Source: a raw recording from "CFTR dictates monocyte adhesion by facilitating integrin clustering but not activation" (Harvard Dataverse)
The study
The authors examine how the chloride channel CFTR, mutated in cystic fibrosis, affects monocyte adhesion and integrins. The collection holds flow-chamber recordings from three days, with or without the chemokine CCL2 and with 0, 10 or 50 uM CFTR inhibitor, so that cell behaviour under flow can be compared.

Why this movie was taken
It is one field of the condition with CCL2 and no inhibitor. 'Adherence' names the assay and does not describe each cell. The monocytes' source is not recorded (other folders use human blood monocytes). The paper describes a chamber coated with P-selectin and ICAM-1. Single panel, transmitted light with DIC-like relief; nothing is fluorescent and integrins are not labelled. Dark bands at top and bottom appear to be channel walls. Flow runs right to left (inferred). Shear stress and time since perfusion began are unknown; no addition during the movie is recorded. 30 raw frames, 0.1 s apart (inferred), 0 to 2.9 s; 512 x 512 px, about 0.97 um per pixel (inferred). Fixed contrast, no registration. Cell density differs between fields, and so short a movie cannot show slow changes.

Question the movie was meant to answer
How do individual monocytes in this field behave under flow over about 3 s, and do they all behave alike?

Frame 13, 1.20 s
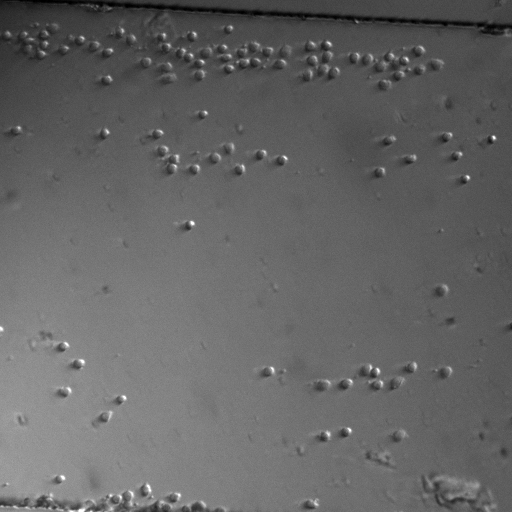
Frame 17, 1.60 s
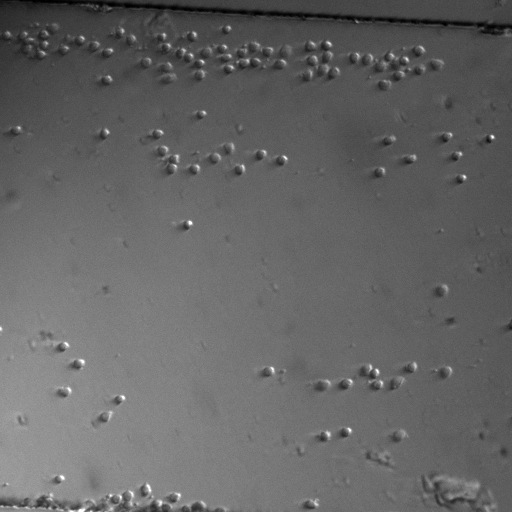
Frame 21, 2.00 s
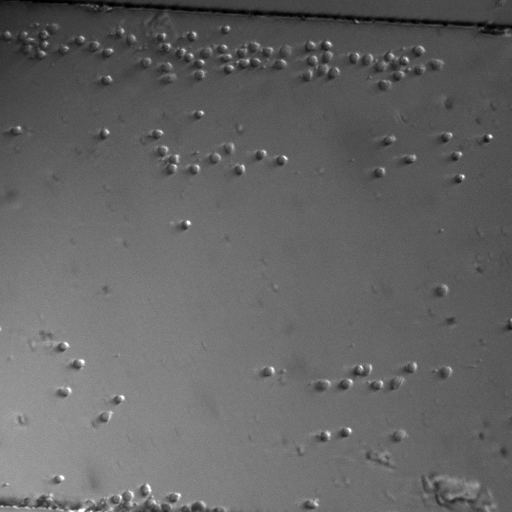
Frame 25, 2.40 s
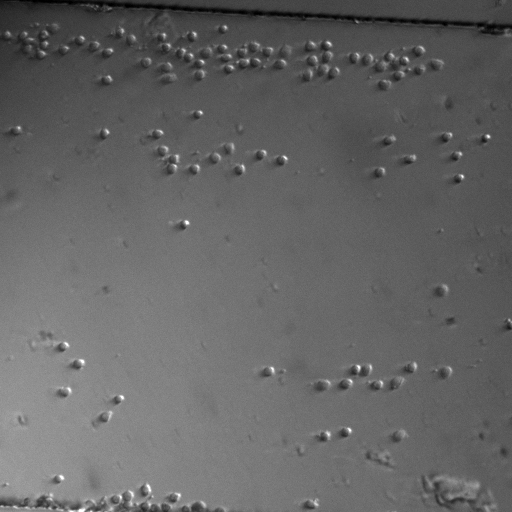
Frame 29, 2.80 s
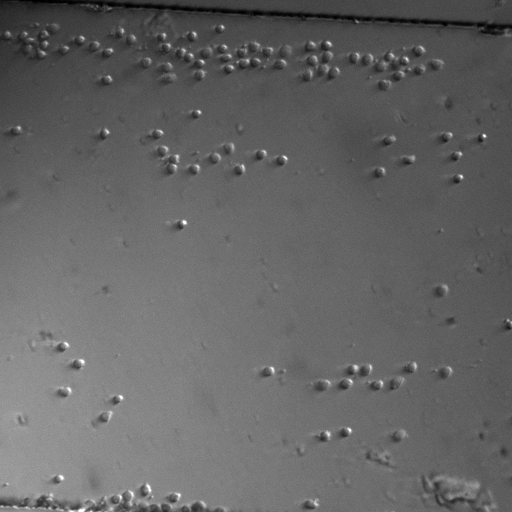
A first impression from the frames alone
A small cell crosses the outline of a held neighbour, probably over its top, and lingers there instead of being swept off. Seen: the small cell jumps about 10 µm between 1.7 and 1.8 s. At 1.8 and 1.9 s it overlaps the larger cell's outline, and by 2.0 s it lies downstream, displaced only about 3 µm sideways. Passing beside a neighbour of similar width would need a larger detour, so it probably climbed over, though a deformable neighbour could allow a squeeze. A cell lifted into faster fluid should speed away. This one slows to a few µm per 0.1 s while still overlapping, which suggests (inference) that the neighbour's membrane briefly acted as an adhesive surface, for example through L-selectin and PSGL-1. That would be leukocyte-on-leukocyte rolling within a CCL2-treated monocyte layer.

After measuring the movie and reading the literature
Rolling cell jumps across a stuck neighbour
In one event, a small monocyte held up behind a stuck neighbour suddenly hopped about 11 µm so that its image lay over that neighbour, slid off the far side within about half a second and rolled on; what let it go and what slowed it were not tested.

Untested first: nothing in these movies measures height, labels a tether or blocks a receptor. What is shown is one event in projection; why the cell let go and what braked it are inference.

Monocytes on P-selectin stick, slip and hop. Most cells here are held and a few roll. One roller spends 1.7 s against the upstream edge of a larger held cell, creeping at about 1.6 px/s and slightly sideways. Between frames 18 and 19 it jumps 11 px (about 10.7 µm), and in frame 19 the two contrast centres lie only about 3-5 px apart. It then moves 2.3, 2.3, 0.5 and 0.2 px per frame, leaves the far side and rolls on at about 8 px/s. The held cell is not displaced, the stage does not drift and no frames are skipped. The observation stands, 1 event.

Could the imaging make it? Not the jump. 'Over the top', however, is read from a two-dimensional projection averaged over up to 0.1 s. Contrast falls by about 30% but sharpness does not, so no rise is demonstrated and a flank squeeze remains possible (about 20%).

That the neighbour's membrane braked the cell is weakly supported. In frames 19-21 it moves at 23 px/s, faster than the field's rollers (1.3-6.7 px/s), so 'lingers' is too strong. Three rollers elsewhere, two of them isolated, jumped about 7 px and stopped without crossing anyone. Broken tethers give such jumps. Against my own reading, 0 of 7 comparable rollers in this field stepped more than 1.8 px, this hop exceeds the usual ~2 µm tether jump, and no tether is seen. The neighbour probably matters at least as an obstacle.

One of five other movies, CCL2 field 8, shows a similar crossing of a held cell. A looser case without CCL2 passes a rolling neighbour with partial overlap, and a third cell goes round the flank. The automatic overlap search missed the main event and half its candidates were not viewed, so absence elsewhere and any role of CCL2 are unknown.

The nearest opened paper, an L-selectin review, states that human monocytes tether and roll on adherent leukocytes through L-selectin/PSGL-1. Only a label-free example is left as new. The record does not mention it; the source paper could not be opened. I favour stop-and-go rolling past an obstacle (about 55%), with neighbour adhesion about 20%.

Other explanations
(a) Leukocyte-on-leukocyte adhesion (L-selectin/PSGL-1 or other), about 20%. For: near-centred overlap in f19 with only 2.3 px in the next 0.1 s; no other roller in this field jumped (0 of 7), so the neighbour matters somehow; known for human monocytes. Against: the same braking was seen in three rollers not crossing a neighbour; overlap lasts about 3 frames; speed while overlapping is higher than on the coating; no molecule labelled. A mixture with the tether account is possible. (b) Squeeze or detour round the flank, about 20%. For: y moved 1.8 px to one side before the jump and then back; sharpness did not fall; flank passage seen in CCL2 field 4. Against: f19 lateral offset is only about 2 px and the held edge did not move. (c) Hydrodynamic slowing in the lee of the neighbour alone, about 4%. (d) Splice, drift or display artefact, <1%.

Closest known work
Nearest opened: PMC6527602 (passages), L-selectin review: L-selectin/PSGL-1 in trans gives secondary tethering and rolling of human monocytes on already adherent leukocytes (citing Lim 1998, human monocytes on P-selectin, and Alon 1996). Same: cell type, P-selectin, cell-on-cell contact. Differs: that is capture of bystander cells; here an already rolling cell crosses one neighbour, with no molecular test. PMC4928115 (passages opened): tether breaks cause forward microjumps on P-selectin, several breaks a very large jump. Same: jump then slowing. Differs: labelled tethers, side view, mouse neutrophils at high shear, no neighbour. PMC8230032 (passages opened): review; tethers up to about 20 µm, jump about 2 µm. PMC3281875 (abstract opening in search only): side-view flow around adherent cells. PMC2121073 (Alon 1996): could not be opened, known only from the citation. What is left as new: only a label-free example of a rolling monocyte crossing a held one and rolling on.

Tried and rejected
Focus as a height measure: contrast fell but sharpness did not, and template subtraction is not strictly additive in DIC-like images, so height stays unproven. Frame 18 as a mixture of frames 17 and 19: poor fit (residual 5.61 against 7.01) and no ghost at the landing site; its dimming fits a pure 0.84 scaling rather than blur, perhaps departure late in the exposure; transit speed not estimated. Automatic tracking swaps identities at overlaps: it split this event and gave 3.7 px, and the overlap search returned nothing in the main movie, so its negatives do not count. Seven of its 14 candidates elsewhere were not viewed. A main-movie jump at the bottom wall (142,505) was discarded as an unreliable link. CCL2 field 3 (50,380) and no-CCL2 field 9 (443,45, on the wall) were not clear crossings.

